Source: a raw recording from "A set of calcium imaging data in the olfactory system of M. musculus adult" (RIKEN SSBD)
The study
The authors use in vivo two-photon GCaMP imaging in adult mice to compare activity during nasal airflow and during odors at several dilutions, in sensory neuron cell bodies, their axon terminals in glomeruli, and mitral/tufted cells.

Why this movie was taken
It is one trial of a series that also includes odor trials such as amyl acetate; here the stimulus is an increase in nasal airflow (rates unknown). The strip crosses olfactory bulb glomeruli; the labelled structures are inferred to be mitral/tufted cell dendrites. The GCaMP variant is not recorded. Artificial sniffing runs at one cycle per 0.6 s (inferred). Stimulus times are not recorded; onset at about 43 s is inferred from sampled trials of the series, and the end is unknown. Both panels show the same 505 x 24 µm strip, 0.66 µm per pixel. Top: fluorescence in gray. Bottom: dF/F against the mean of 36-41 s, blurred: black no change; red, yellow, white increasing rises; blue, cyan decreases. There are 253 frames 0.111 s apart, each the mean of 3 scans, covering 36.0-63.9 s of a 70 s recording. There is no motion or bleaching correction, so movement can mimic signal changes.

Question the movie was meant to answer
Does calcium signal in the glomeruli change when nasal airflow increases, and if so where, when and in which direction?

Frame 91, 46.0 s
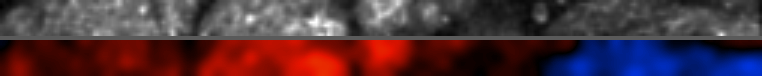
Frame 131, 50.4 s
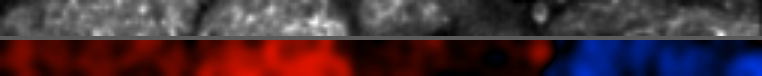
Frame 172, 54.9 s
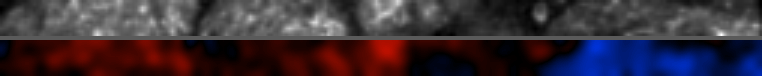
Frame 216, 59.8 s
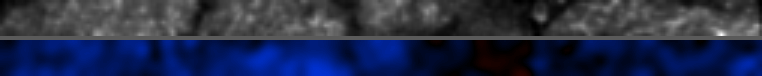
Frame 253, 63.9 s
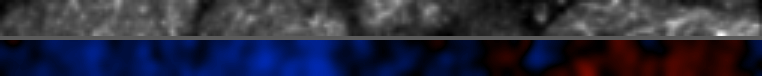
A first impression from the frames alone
The part of the second glomerulus that is most excited at onset later undershoots most deeply. At 44.0 s the excitation in the second glomerulus is concentrated in the lobe facing the third. By 45.5 s the rise is nearly even across the glomerulus. After the response ends, the deepest undershoot (56.7-57.5 s, again at 61.5-62.2 s) lies roughly in that same lobe, and the kymograph through this side stays below baseline from about 56.1 s to the end with small pulses. Inference: the after-effect is probably set locally within the glomerulus, for example by adapted sensory terminals, presynaptic inhibition or after-hyperpolarised tufts of particular cells, and not by one uniform inhibitory signal to the whole glomerulus. Known in general: one glomerulus holds tufts of several mitral and tufted cells and local periglomerular contacts, so subregions could differ. Alternatives: focus drift in the brightest patch, or activity-driven blood volume absorbing light. Earlier notes describe the undershoot but not this spatial match.

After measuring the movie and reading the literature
Uneven after-dip in a glomerulus may mirror responsiveness
In one recording, the side of one olfactory glomerulus that brightened most when nasal airflow rose also dimmed most afterwards, but that side also responds more to an odor, so the pattern may only mean that it shows every change more strongly.

What could not be tested comes first: there is one airflow trial, one strip, no calcium-insensitive channel and no separate view of sensory terminals. Everything below concerns one glomerulus in 1 of 1 airflow trial unless stated.

The observation holds. When airflow rises at about 43 s, the second glomerulus brightens from 0.27 dF/F on its left to 0.60 on the side facing the third. After about 56 s it falls below baseline, further on that same side (-0.146 against -0.105, ratio 1.39). Onset and undershoot correlate pixel by pixel at r=-0.77, -0.52 given brightness and only -0.15 given brightness and position. The third glomerulus shows it too, the first hardly.

Must the after-effect then be set locally? In this glomerulus it need not be. The undershoot map is fitted by one scalar times the pre-stimulus sniff ripple (error 0.0177) or times the onset map of an odor (0.018), better than by its own onset map (0.0285) or a flat dip (0.0315). Given the odor map, airflow onset adds nothing (r=0.02). The sniff ripple falls to similar fractions on both sides, 0.42 and 0.47, although the interval on the difference is wide (-0.09 to 0.19). The odor gave the same mean excitation on each side (0.138 and 0.232 against 0.132 and 0.222) and no dip, so excitation alone is not sufficient; that is one trial against one.

Several measurements go the other way. Given the ripple map, onset still predicts undershoot (-0.62). In the third glomerulus onset predicts undershoot whichever map is controlled (-0.55 to -0.84). The spatial profile is not strictly fixed: its right/left ratio runs from 1.34 to 2.14 across conditions. The first glomerulus fits no scalar map better than a flat dip (all). I therefore put the glomerulus-wide reading at 60%, the local one at 20%, and call the interpretation undecided.

Could processing produce it? The 4 µm blur, the averaging of three scans and dF/F without offset subtraction make neighbouring pixels agree and can create a shared gradient: offset or static light scales rises and dips alike. Removing the display floor weakens the gradient but leaves it; the true offset is unknown. Lateral drift would give at most 0.004 dF/F. Axial drift is not excluded. The clip ends at 63.9 s, so recovery is unseen.

Cause and cell type are untested. The nearest paper opened, PMC4585128, reports reduced glomerular responses after long odor exposure, without maps inside a glomerulus. The likely source paper could not be read.

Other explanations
- Local after-effect set by each subregion's own excitation (first reader): about 20%. For: items a-c above, and r=-0.77. The mid map comes from the same response, so its good fit is compatible with this rival. Against: onset excess is not predictive in G2, and matched total excitation by odor leaves no dip.
- Baseline scaling (detector offset, static out-of-focus light) is the main source of the shared profile: not exclusive of the best explanation. r(brightness, undershoot)=-0.77; removing the display floor cuts the undershoot gradient over five bins from 1.65x to 1.37x. True offset unknown.
- Focus drift as the whole cause: about 10%. Lateral drift is too small, and texture is preserved; axial drift without a reference channel is untested.
- Blood-volume absorption: about 5%. It would be expected to follow excitation, which was matched in the odor trial with no dip, and would not cut ripple by more than half while the mean falls 10-15%. Blood flow itself was not measured.
- Sniffing stopped or weakened for the whole strip: excluded for this trial, glomerulus 4 ripple post/pre 1.05 (0.94-1.18).

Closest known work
Nearest opened: PMC4585128 (passages). After 30 s of odor, mitral/tufted glomerular responses fall to about 70% and recover by 6 min, attributed to reduced peripheral input. Same: reduced responsiveness after a stimulus. Differs: odor, wide-field, test pulses, no map within a glomerulus.
- PMC13116878 (passages): tonic glomerular activity partly driven by airflow. Same: an airflow-driven baseline that can fall. Differs: between glomeruli, no after-effect of a flow step.
- PMC8270923 (passages): at least two presynaptic sensitivity profiles per Xenopus larval glomerulus. Same: heterogeneity within a glomerulus. Differs: species, sensory axons, no undershoot.
- PMC6597857 (passages): inhalation-linked suppression in mitral/tufted cells, also with clean air. Differs: per cell, not after a flow step.
- PMC6175855 (passages): signals of one glomerulus; no subregion after-effect in the passages returned.
- PMC5890244 (abstract only): sister mitral/tufted cells respond diversely; no after-effect map.
Left as new: only a single-trial description that onset and undershoot share a profile within one mouse glomerulus.

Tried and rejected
- Onset excess as specific predictor: rejected in G2 against the mid and odor maps, but not against pre-stimulus ripple in G2, and not rejected in G3.
- A strictly fixed gain map: rejected, R/L varies from 1.34 to 2.14 across conditions.
- My earlier wording that odor excites G2 more throughout: rejected. Its onset is higher, the 45.3-46.6 s level lower, and the integral equal.
- Detector offset as sole cause: gradient shrinks but persists. Lateral drift: predicted effect too small. First registration run failed on an argument and was rerun.
- Positive control for undershoot in the odor trial: G3, -0.125 with ripple 0.24 of pre.

